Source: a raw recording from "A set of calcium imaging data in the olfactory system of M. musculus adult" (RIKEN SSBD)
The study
In vivo two-photon GCaMP imaging of the adult mouse olfactory system, from sensory neurons to mitral/tufted cells, comparing activity during nasal airflow and during odors at several dilutions.

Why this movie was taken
It is one of many recordings in the set, here a full-field odor trial with para-anisaldehyde (1:100, inferred from the file name). The mouse is living and tracheotomized, with artificial sniffing, one cycle per 0.6 s (inferred). GCaMP3 is in mitral/tufted cells (dendrites in glomeruli, inferred). Both panels show the same 509 x 509 µm field. Left: fluorescence in gray. Right: dF/F against the mean of 48-53 s; black no change, red +30%, yellow +80%, white +150% or more, blue -25%, cyan -50%. 88 frames, 0.429 s apart, 3-frame running mean, from 39.9 to 77.3 s of an 81 s recording. Stimulus times were not recorded; odor onset at about 55 s is inferred from other trials, and its end is unknown. No motion or bleaching correction; single sniffs are not resolved, and fast flicker or banding may be aliasing. The recording was not chosen for its content and may be uneventful.

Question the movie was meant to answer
Does fluorescence change around the inferred odor time, and if so where, in which direction and for how long?

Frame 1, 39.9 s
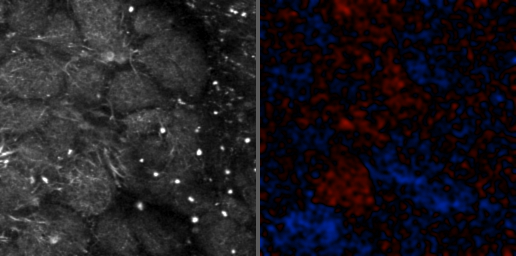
The olfactory bulb's glomerular layer is at rest here, about 15 s before the inferred odor. Each rounded patch of neuropil is a glomerulus, where, as known from other work, axons of sensory neurons sharing one odorant receptor release glutamate onto the apical dendritic tufts of mitral and tufted cells. GCaMP3 in those tufts brightens as calcium enters during synaptic input and spiking. Periglomerular and short-axon cells shape this output through inhibition, so an odor can excite some glomeruli and suppress others. Thicker processes run along and between the glomeruli, probably dendrites heading into their tufts. The compact bright spots are unidentified.

Para-anisaldehyde will test which glomeruli respond, in which direction and for how long, on top of activity driven by artificial sniffing, since airflow alone can excite sensory neurons mechanically.

The baseline is not perfectly uniform. One glomerulus sits modestly above its 48-53 s reference across nearly its whole outline, while neighbouring territories sit slightly below theirs. Such glomerulus-shaped differences suggest that tufts sharing an input fluctuate together, probably with ongoing or airflow-driven activity, though aliased sniffing or a small tissue shift could contribute. Elsewhere the differences are weak and finely mottled, mostly noise, and no glomerulus shows a strong calcium rise.

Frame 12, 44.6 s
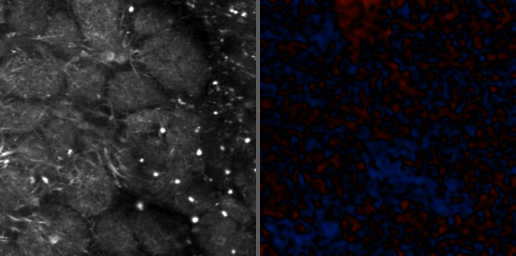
The glomeruli remain at rest, and their weak baseline differences turn out to be transient. The glomerulus that stood above its reference at 39.9 s was back near baseline within about a second and showed no comparable rise afterwards, so its mitral/tufted tufts were not in a sustained active state. The territory diagonally below it went from about 6% under its reference to about 6% over it, then under again by 44.6 s, while the neighbouring glomerular region on its other side dipped repeatedly. A glomerulus at the field's edge is now modestly raised.

These reversals still follow patches of roughly glomerular size, which fits tufts sharing receptor input and local inhibition fluctuating together. A regular 0.6 s sniff sampled every 0.429 s would alias to a cycle of about 1.5 s, but the three-frame mean should damp it to about a fifth, so steady airflow-locked calcium is a weaker explanation than irregular shared drive. The tissue shifts sideways by less than half a micrometre, too little to move whole glomeruli. An odor response will have to be stronger or longer-lasting than this flicker.

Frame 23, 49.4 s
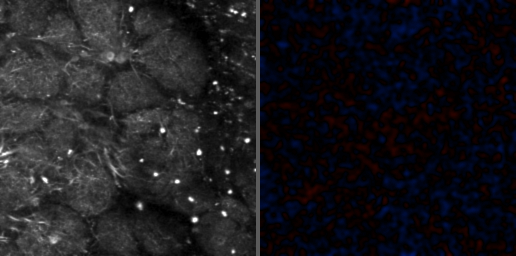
The glomeruli are still at rest, but one of them keeps producing brief calcium rises. The mitral/tufted tufts of the glomerulus at the field's edge, raised at 44.6 s, were back near baseline by 45.5 s. They rose again by about 6% around 48.5 s, roughly within the same outline, and had fallen by 49.4 s. This recurrence probably reflects intermittent shared drive from receptor input or local excitation. The large glomerular region that was dipping recovered by 46.3 s, and another territory stayed faintly raised from about 45.5 to 47.6 s, so the fluctuations are not synchronous across the bulb.

The flatter map at 49.4 s does not show the circuit quieting, because this moment falls inside its own reference window. No sustained response has appeared before the inferred odor.

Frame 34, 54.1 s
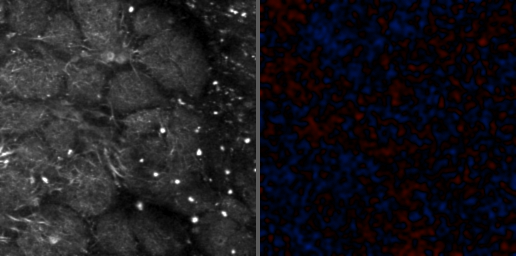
The bulb is still in its resting state just before the inferred odor, with weak activity moving among glomeruli. Early in the interval, the mitral/tufted tufts of one glomerulus rose about 4% above reference while an adjacent one sat below. By 51.9-52.4 s the pair had reversed, and at 53.2 s a third, rounded glomerulus briefly rose across much of its outline before returning close to baseline by 54.1 s.

The opposite signs in neighbours could reflect lateral inhibition through short-axon and periglomerular cells, but one exchange cannot separate that from independent fluctuations. A rise followed by a dip is also partly expected here, because most of these moments help define the reference.

A broad dip at 50.2 s, then a rise at 51.1 s, each only 1-4%, crossed several glomeruli and weakly touched unresponsive tissue too, so shared airflow drive, aliasing or a small change in overall brightness fits better than a single receptor channel. At 54.1 s, outside the reference window, the differences are still weak and mixed, and no glomerulus shows a sustained response.

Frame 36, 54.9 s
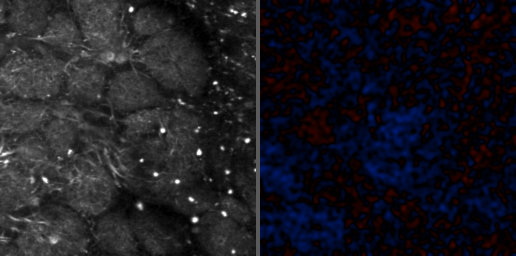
Calcium is falling in several groups of mitral/tufted tufts just before the inferred odor onset, while one glomerulus stays slightly active. The large glomerular region crossed by fine processes goes from mixed at 54.1 s to weakly below reference at 54.5 s, then more broadly at 54.9 s. A glomerulus near the field's corner dips by 54.9 s, its decrease stopping near the border with its neighbour. A small rounded glomerulus between them stays modestly raised throughout, its rise filling more of its outline.

Mixed signs in separate glomeruli argue against a uniform brightness or focus change. The falls probably reflect reduced ongoing drive or added inhibition from periglomerular and short-axon cells, letting calcium clear from the tufts.

Because of the running mean, this moment may include signal from just after 55 s, so early odor suppression or an airflow change is possible. The decreases remain weak and resemble earlier dips, and no strong excitation accompanies them, so persistence must decide.

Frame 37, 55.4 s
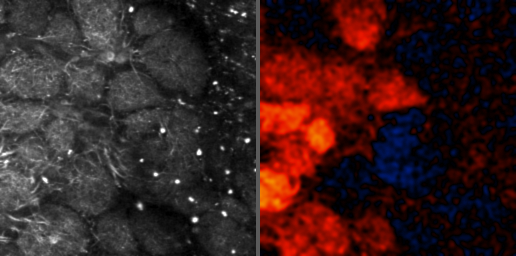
The odor response has begun: mitral/tufted tufts in many glomeruli load with calcium together, while one large territory stays suppressed. The small rounded glomerulus that was slightly raised before, and two territories at the field's edge, rise most, past 30%. Others, including the corner glomerulus that dipped at 54.9 s, rise less, so that dip was not lasting odor suppression. The glomeruli hold their positions, and the rises stop at their borders, so movement is a poor explanation.

Para-anisaldehyde at this high concentration probably activates many receptor types, whose axons release glutamate onto the tufts, with external tufted cells possibly amplifying it. The large glomerulus at the other side stays near baseline, so the drive is selective.

The region crossed by fine processes remains below reference beside excited neighbours, which fits lateral inhibition by periglomerular and short-axon cells, although its dip predates this rise. The running mean dilutes this first step, so the real rise is probably larger and sharper.

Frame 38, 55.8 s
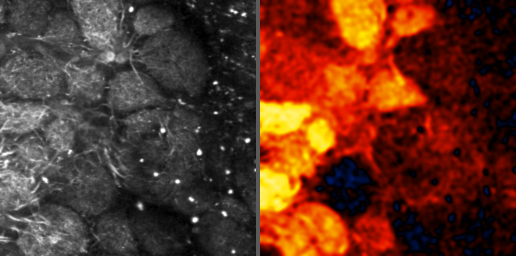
The odor response is growing fast and recruiting more glomeruli. Mitral/tufted tufts in the small rounded glomerulus and the edge territories have roughly doubled their rise, to about 80% or more. A small glomerulus near the top of the field, at baseline at 55.4 s, now rises about 45%. In two repeat trials of this field it is already 20-30% up in the first response frame, so its lateness here probably reflects sniff and scan timing at least as much as a slow circuit delay.

Calcium also rises by about 30% in a thin process along the triangular glomerulus, probably a dendrite, and by about 45% in the bright round body near the convergence of processes, perhaps a juxtaglomerular or tufted cell. The weaker haze between glomeruli may be dendrites or out-of-focus signal.

The fine-process region now stands about 10% above reference, so the dip that accompanied onset was brief. A neighbouring glomerulus instead stays weakly below reference, bordered by strongly excited ones. Lateral inhibition could hold it down, but lost ongoing drive could too. The large glomerulus beside the triangular one barely responds, so the drive remains selective.

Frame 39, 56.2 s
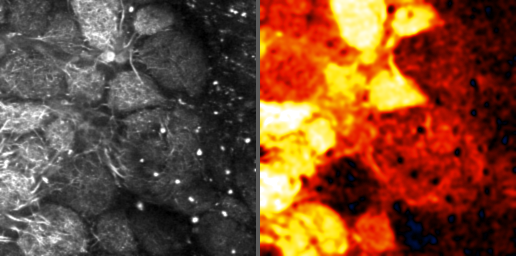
Mitral/tufted tufts are still loading with calcium in the glomeruli already recruited. The most active ones now exceed 100%, and the triangular glomerulus has climbed from about 50% to roughly 100%. A three-frame mean would turn even an abrupt onset into such a ramp, so the true rise may be faster.

The large left-hand glomerulus stays near 30% while its neighbours climb, so its drive or local inhibition probably limits it early. The region crossed by fine processes now rises weakly, about 20-25%, with more along its border dendrites. The large glomerulus beside the triangular one still barely responds.

The glomerulus held below reference has returned to about baseline, so any suppression was brief, or is now masked by scattered light from excited neighbours.

The bright round body where processes converge now rises about 80%, supporting a juxtaglomerular or tufted cell, though surrounding neuropil could contribute. The compact bright spots stay flat within responding tissue, so they are probably autofluorescent or detector-saturated rather than active tufts.

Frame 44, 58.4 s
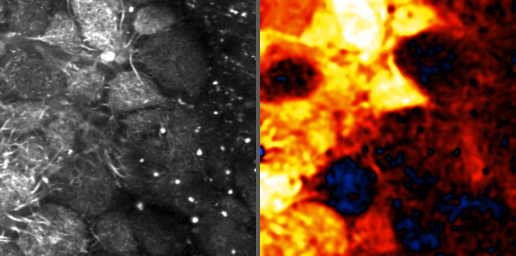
The bulb is splitting the broad onset into sustained and transient responses, and one glomerulus drops below its resting level. Mitral/tufted tufts in the triangular glomerulus peak near 130% around 56.7-57.1 s and are still above 100%, so input there persists. The left-edge glomerulus below the large left-hand one falls much faster, from about 140% to 60%, perhaps through sensory adaptation or presynaptic inhibition, whereas the lower left-edge one stays near 130%. The wedge-shaped glomerulus near the top loads late, from about 35% at 56.2 s to about 100% by 57.5 s, and the bright round body at the process convergence exceeds 120%, further supporting an active cell.

The large left-hand glomerulus drops from about 30% to near baseline by 58.0 s although its neighbours stay excited. The fine-process region also returns close to baseline, with only its border dendrites still raised.

The round glomerulus beside it is now suppressed across its outline, by about 5% on average and 10-15% in places. Its sharp border and still-active neighbours favour periglomerular and short-axon inhibition over a focus change, though withdrawal of ongoing drive is possible. The large glomerulus beside the triangular one is back at baseline.

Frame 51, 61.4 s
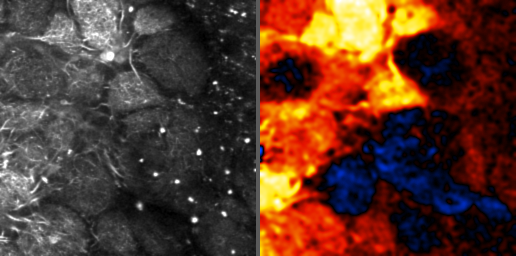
Suppression is now spreading into more mitral/tufted tufts while excitation wanes elsewhere. The large region crossed by fine processes goes from patchy and near baseline at 58.4 s to largely below reference by 60.5 s, reaching about -5% in its core and -12% in the extension leading away from the excited glomeruli, then holds. The raised process on its border fades too. The round suppressed glomerulus stays low, at about -5 to -8%, without clearly deepening.

Excited tufts lose calcium unevenly: most left-hand glomeruli fall from about 60-75% to 30-55%, the triangular one from about 105% to 70%, whereas the large upper, wedge-shaped and lower left-edge ones remain above 100%. That fits glomerulus-specific adaptation or presynaptic inhibition better than one abrupt odor offset, although the offset time is unknown. In other mice, habituation during a long odor was traced mainly to sensory neurons rather than their synapse in the bulb (PMC4585128).

Suppression growing as neighbours decline suggests slowly building inhibition or slow calcium clearance after tonic drive drops; fading scattered light could also unmask it. Bleaching alone would not spare adjacent tissue that stays slightly raised. One compact bright spot remains flat inside the suppressed band, again suggesting it is not an active tuft.

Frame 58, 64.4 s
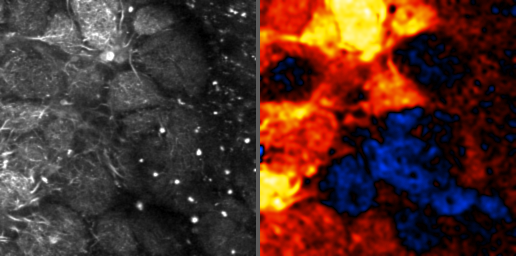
Excitation is narrowing to fewer glomeruli while suppression of the region crossed by fine processes consolidates. Mitral/tufted tufts in the triangular glomerulus lose calcium gradually, from about 70% to 45%, and its attached process fades with them. The large upper glomerulus and the lower left-edge one both remain near 95-100%. GCaMP3 typically decays within seconds or less, so these tufts are probably still receiving input about 9 s after onset. The smooth, uneven decline again favours glomerulus-specific adaptation or presynaptic inhibition over a sudden odor offset.

The fine-process region becomes more continuously suppressed, about -8% in its core, -15% in its extension and close to -20% in places, even as its triangular neighbour weakens. Its decrease therefore does not simply track that neighbour; broader short-axon cell input, lost tonic drive or less scattered light could explain it. The round suppressed glomerulus does not deepen, and the large one beside the triangular glomerulus stays within a few percent of baseline, so suppression too has glomerulus-specific timing. Unresponsive tissue keeps its brightness, so bleaching contributes little.

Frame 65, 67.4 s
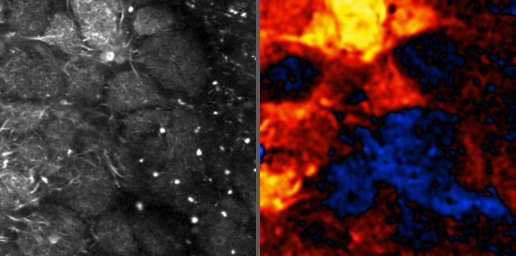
The odor response fades gradually until 67.0 s, then several glomeruli lose calcium together. Mitral/tufted tufts in the bottom-left glomerulus decline first, from about 20% to 10%, and the triangular glomerulus slips toward 30%, while the left-edge group largely holds. At 67.4 s that group drops within one frame step: its upper members lose a quarter to a half of their rise, the strong lower one falls from about 80% to 60%, and the bottom-left glomerulus nears baseline. The large upper glomerulus stays near 80%.

A shared step after slow, uneven decay fits withdrawal of odor drive, its start softened by the running mean. A missed sniff could mimic it, so continued decline must decide; slight movement could not, since the tissue stays in register.

Suppression through the fine-process region extends slightly, and weak dips in the large left-hand glomerulus and beside the triangular one fill in slightly, so inhibition or reduced tonic drive outlasts the first excitatory losses. The bright body at the process convergence shows a dimmer centre, consistent with GCaMP3 exclusion from a nucleus, and thus a cell body.

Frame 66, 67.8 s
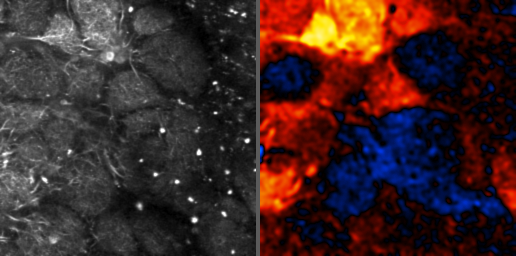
Odor-driven excitation keeps collapsing, but one glomerulus goes the other way. The large upper glomerulus, near 80% a frame earlier, falls to about 60%, its small upper neighbour drops to about 30%, and the strong left-edge glomerulus falls from about 60% to 45%. This continued, widening decline makes odor withdrawal more likely than a missed sniff, with the tufts now clearing calcium as receptor input fades. The triangular glomerulus stays near 30%, so decay is uneven.

Mitral/tufted tufts in the wedge-shaped glomerulus beside the large upper one instead rise from about 70% to 95%, and a patch at the far edge, beyond the suppressed region, also increases, from about 8% to 16%. Neither fits bleaching or uniform dimming. Release from inhibition or an off-response of its receptor input could explain the rise, but persistence must show whether it is real.

The large left-hand glomerulus and the one beside the triangular glomerulus slip slightly further below baseline and the fine-process region stays suppressed, so inhibition or lost tonic drive outlasts excitation.

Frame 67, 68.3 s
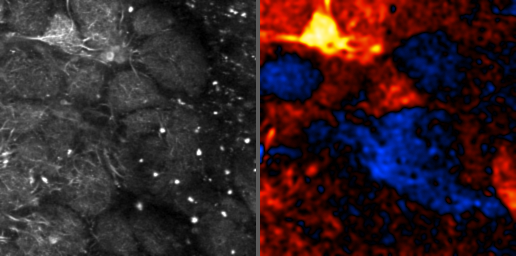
Excitation now collapses across most of the bulb while one glomerulus keeps gaining calcium, which strengthens the case for odor withdrawal. Mitral/tufted tufts in the large upper glomerulus fall from about 60% to 25%, and the strong left-edge glomerulus drops to about 15%, as calcium clears with fading receptor input. The small rounded glomerulus even dips slightly below reference.

The wedge-shaped glomerulus instead climbs to about 115%, and the thin processes leaving it, probably dendrites of the same cells, stay bright. Disinhibition or an off-response fits, though the running mean makes consecutive frames overlap. In two repeat trials of this field the same glomerulus rises at the same time, so this is a reproducible response rather than a chance fluctuation. The far-edge patch also stays raised.

Inhibition is reorganizing too. The large left-hand glomerulus becomes suppressed across its whole outline, by about 12%, while the rounded glomerulus between the fine-process region and the left-edge glomerulus returns to baseline. Its recovery as that neighbour collapses could be release from lateral inhibition; less scattered light would have lowered it instead. The core of the fine-process region remains suppressed, so not all inhibition, or loss of tonic drive, ends with excitation.

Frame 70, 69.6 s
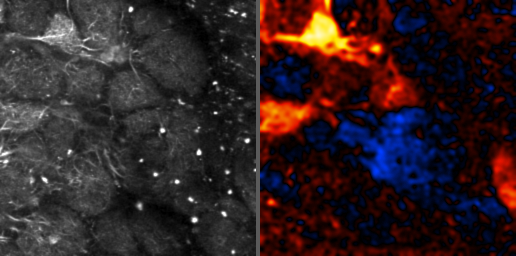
The bulb is moving from odor-driven excitation into an after-odor state, as suppression lifts from some glomeruli and a second glomerulus turns on late. Mitral/tufted tufts in the large upper glomerulus fall from about 25% to 10% by 69.1 s, and the cell body at the process convergence dims, which fits lost receptor input. The small upper neighbour, strongly excited before, undershoots slightly below reference. The wedge-shaped glomerulus and its processes peak near 130% at 68.7 s and stay above 100%, so its late rise is real and sustained.

The left-edge glomerulus just below the large left-hand one reverses its decline, climbing from about 12% at 68.3 s to 45%. Its later start than the wedge's suggests glomerulus-specific rebound, disinhibition or off-input rather than one global signal; the running mean hides how abrupt it was.

Suppression beside the triangular glomerulus dissolves first, and the large left-hand glomerulus recovers partly by 69.6 s. The fine-process region keeps its core at about -12% but loses most of its outer extension. Such unequal recovery fits inhibition fading or tonic drive returning locally, and argues against bleaching.

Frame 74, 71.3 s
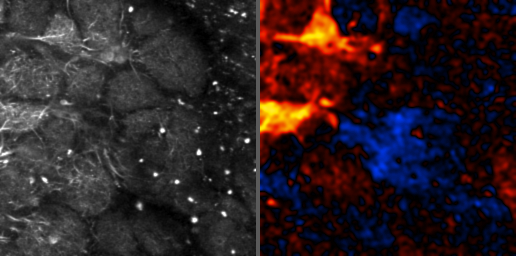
The bulb's after-odor activity is shifting between glomeruli: one late responder reaches a plateau while the first begins to fade. Mitral/tufted tufts in the left-edge glomerulus climb from about 45% to 70% by 70.4 s and then hold. The short processes beside it brighten too, probably dendrites of related cells. The wedge-shaped glomerulus slips from about 110% to 65%, and the far-edge patch fades, so these late responses have separate clocks.

The large left-hand glomerulus switches from suppressed to weakly raised between 69.6 and 70.4 s, and fine filaments sharpen inside it. Real tuft calcium, through rebound or returning receptor drive, therefore fits better than scattered light alone, although a small focus shift could contribute. The round glomerulus that was suppressed during the odor now sits about 5% above reference, another overshoot, while the small upper glomerulus, excited during the odor, settles about 7% below it.

The triangular glomerulus and its attached process reach near baseline, ending its long odor response. The fine-process region keeps its suppressed core, so its inhibition or lost tonic drive outlasts this neighbour's excitation.

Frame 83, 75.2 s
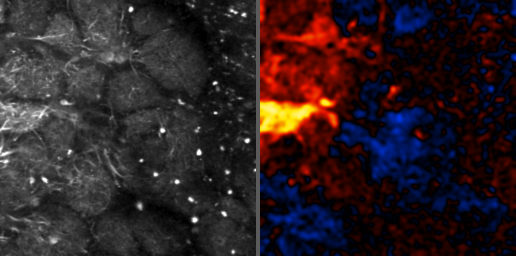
The bulb's late activity keeps separating by glomerulus. Mitral/tufted tufts in the left-edge glomerulus climb again, from about 65% to 80-90% by 73.4-73.9 s, and then hold, so the earlier plateau was only a pause. The wedge-shaped glomerulus and its processes meanwhile fade steadily to about 30%. With GCaMP3's decay, several seconds of elevation probably need continued drive, such as off-input or disinhibition, now ending in one channel but not the other.

The large left-hand glomerulus, suppressed a few seconds ago, fills to roughly 25% at 73.4 s, then eases slightly, and the round glomerulus suppressed during the odor reaches about 10% at 73.0-73.4 s: both rebound beyond recovery. The bottom-left glomerulus instead becomes coherently suppressed by about 5% from 73.9 s, perhaps through new lateral inhibition or loss of tonic drive.

A fine branched process inside the triangular glomerulus, nearly flat at 72.1 s, regains calcium to about 25% by 73.4-73.9 s while the surrounding neuropil stays near baseline. It also stood out there just after odor excitation collapsed, which suggests one cell's dendrite becoming active again, though a slight focus shift is possible. The fine-process region keeps its suppressed core, slightly weakened.

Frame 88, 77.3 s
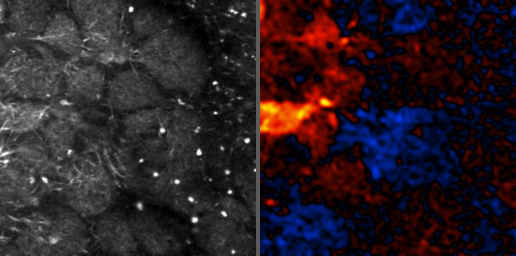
The strongest after-odor response is starting to wane, but the bulb has not returned to rest when the movie ends. Mitral/tufted tufts in the left-edge glomerulus hold near 70-80% until about 76.4 s, then lose calcium to roughly 45%, probably because off-input or disinhibition is weakening. The large left-hand glomerulus fades from about 20% to a patchy 5%, so its rebound was brief, while the rounded glomerulus beside it and the small rounded one below stay weakly raised at about 13%. The wedge-shaped glomerulus stays near 25%.

Suppression in the fine-process region persists at about -8% in its core, slightly weaker than before, and its outer extension returns to baseline. The bottom-left glomerulus and the small upper one also remain low. Persistent inhibition or lost tonic drive fits; unresponsive tissue and the compact bright spots keep their brightness, so bleaching is a poor explanation. The branched process dims by 76.4 s, consistent with a brief dendritic event or a focus shift.

About 22 s after inferred onset, para-anisaldehyde's effects thus still differ in sign and timing between glomeruli.

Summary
In the olfactory bulb, sensory axons carrying one receptor type drive the mitral/tufted tufts of one glomerulus, while periglomerular and short-axon cells shape that output through inhibition. GCaMP3 reports the resulting tuft calcium. Before about 55 s, glomeruli showed only brief fluctuations of a few percent. At 55.4 s many loaded with calcium together, and the strongest passed 100% by 56.2 s. Responses then diverged: the large upper glomerulus stayed near 80-100% until 67.4 s, the triangular one declined slowly, the wedge-shaped one loaded late, and the large left-hand one lost its small rise by 58.0 s. A round glomerulus fell about 6% below reference, and the region crossed by fine processes 8-15%. From 67.4 to 69.1 s most excitation collapsed, probably because the odor was withdrawn. The wedge-shaped glomerulus meanwhile rose again, from about 70% to 130%, followed by a left-edge glomerulus that recovered from 12% to 80-90% by 73.4 s. The round and large left-hand glomeruli overshot their resting level. At 77.3 s these late responses were fading, but suppression persisted in the fine-process region.

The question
Yes, fluorescence changes around the inferred odor time, in both directions. The 54.9 s frame is nearly flat. By 55.4 s many glomeruli rise, and 61.4 s shows strong excitation beside suppressed territories. Most excitation lasts about 12-13 s, and late rises and decreases continue to 77.3 s, when the movie ends. The tissue drifts less than half a micrometre and unresponsive areas keep their brightness, so movement and bleaching explain little. Two repeat trials of the same field (files 8 and 9) show the same onset, collapse and late risers within about one frame.

The movie answers where and in which direction clearly, but duration only partly. Stimulus times were not recorded and the running mean blurs onsets. The repeats make chance unlikely, but without an airflow-only or solvent control they cannot prove that the odor caused every change.

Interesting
1. The wedge-shaped and left-edge glomeruli rise as others collapse (68.3 s, 73.9 s), at different times, and do so in both repeats. This could be disinhibition or off-input. Off-responses were seen in only 2% of responding glomerular regions in another mouse study (PMC3578271). I am confident of the rises, not of their cause. Record valve times, image receptor axons and tufts together, and block GABA receptors locally.

2. The round glomerulus is suppressed during the odor, recovers around 68.3 s as its excited neighbour collapses, then overshoots by 5-10%; both repeats show the same. Lateral inhibition or receptor-level loss of tonic drive could explain this. I have high confidence in the pattern and low confidence in the mechanism, since strong lateral inhibition reaches a mitral/tufted cell from only about 5% of surrounding glomeruli on average (PMC6367436). Silence short-axon cells, and compare receptor-axon calcium with and without airflow.

3. The fine-process region stays low long after the triangular glomerulus beside it returns to baseline, but in the repeats it barely falls. Its resting fluorescence before this odor was about a quarter to a third higher than in those trials, and after the odor it drops toward their level. If file numbers follow recording order, the odor may have ended a tonic high-calcium state rather than started lasting inhibition. I am fairly sure of the persistence and guessing at the cause. Record longer, include blank trials, and image periglomerular and short-axon cells.

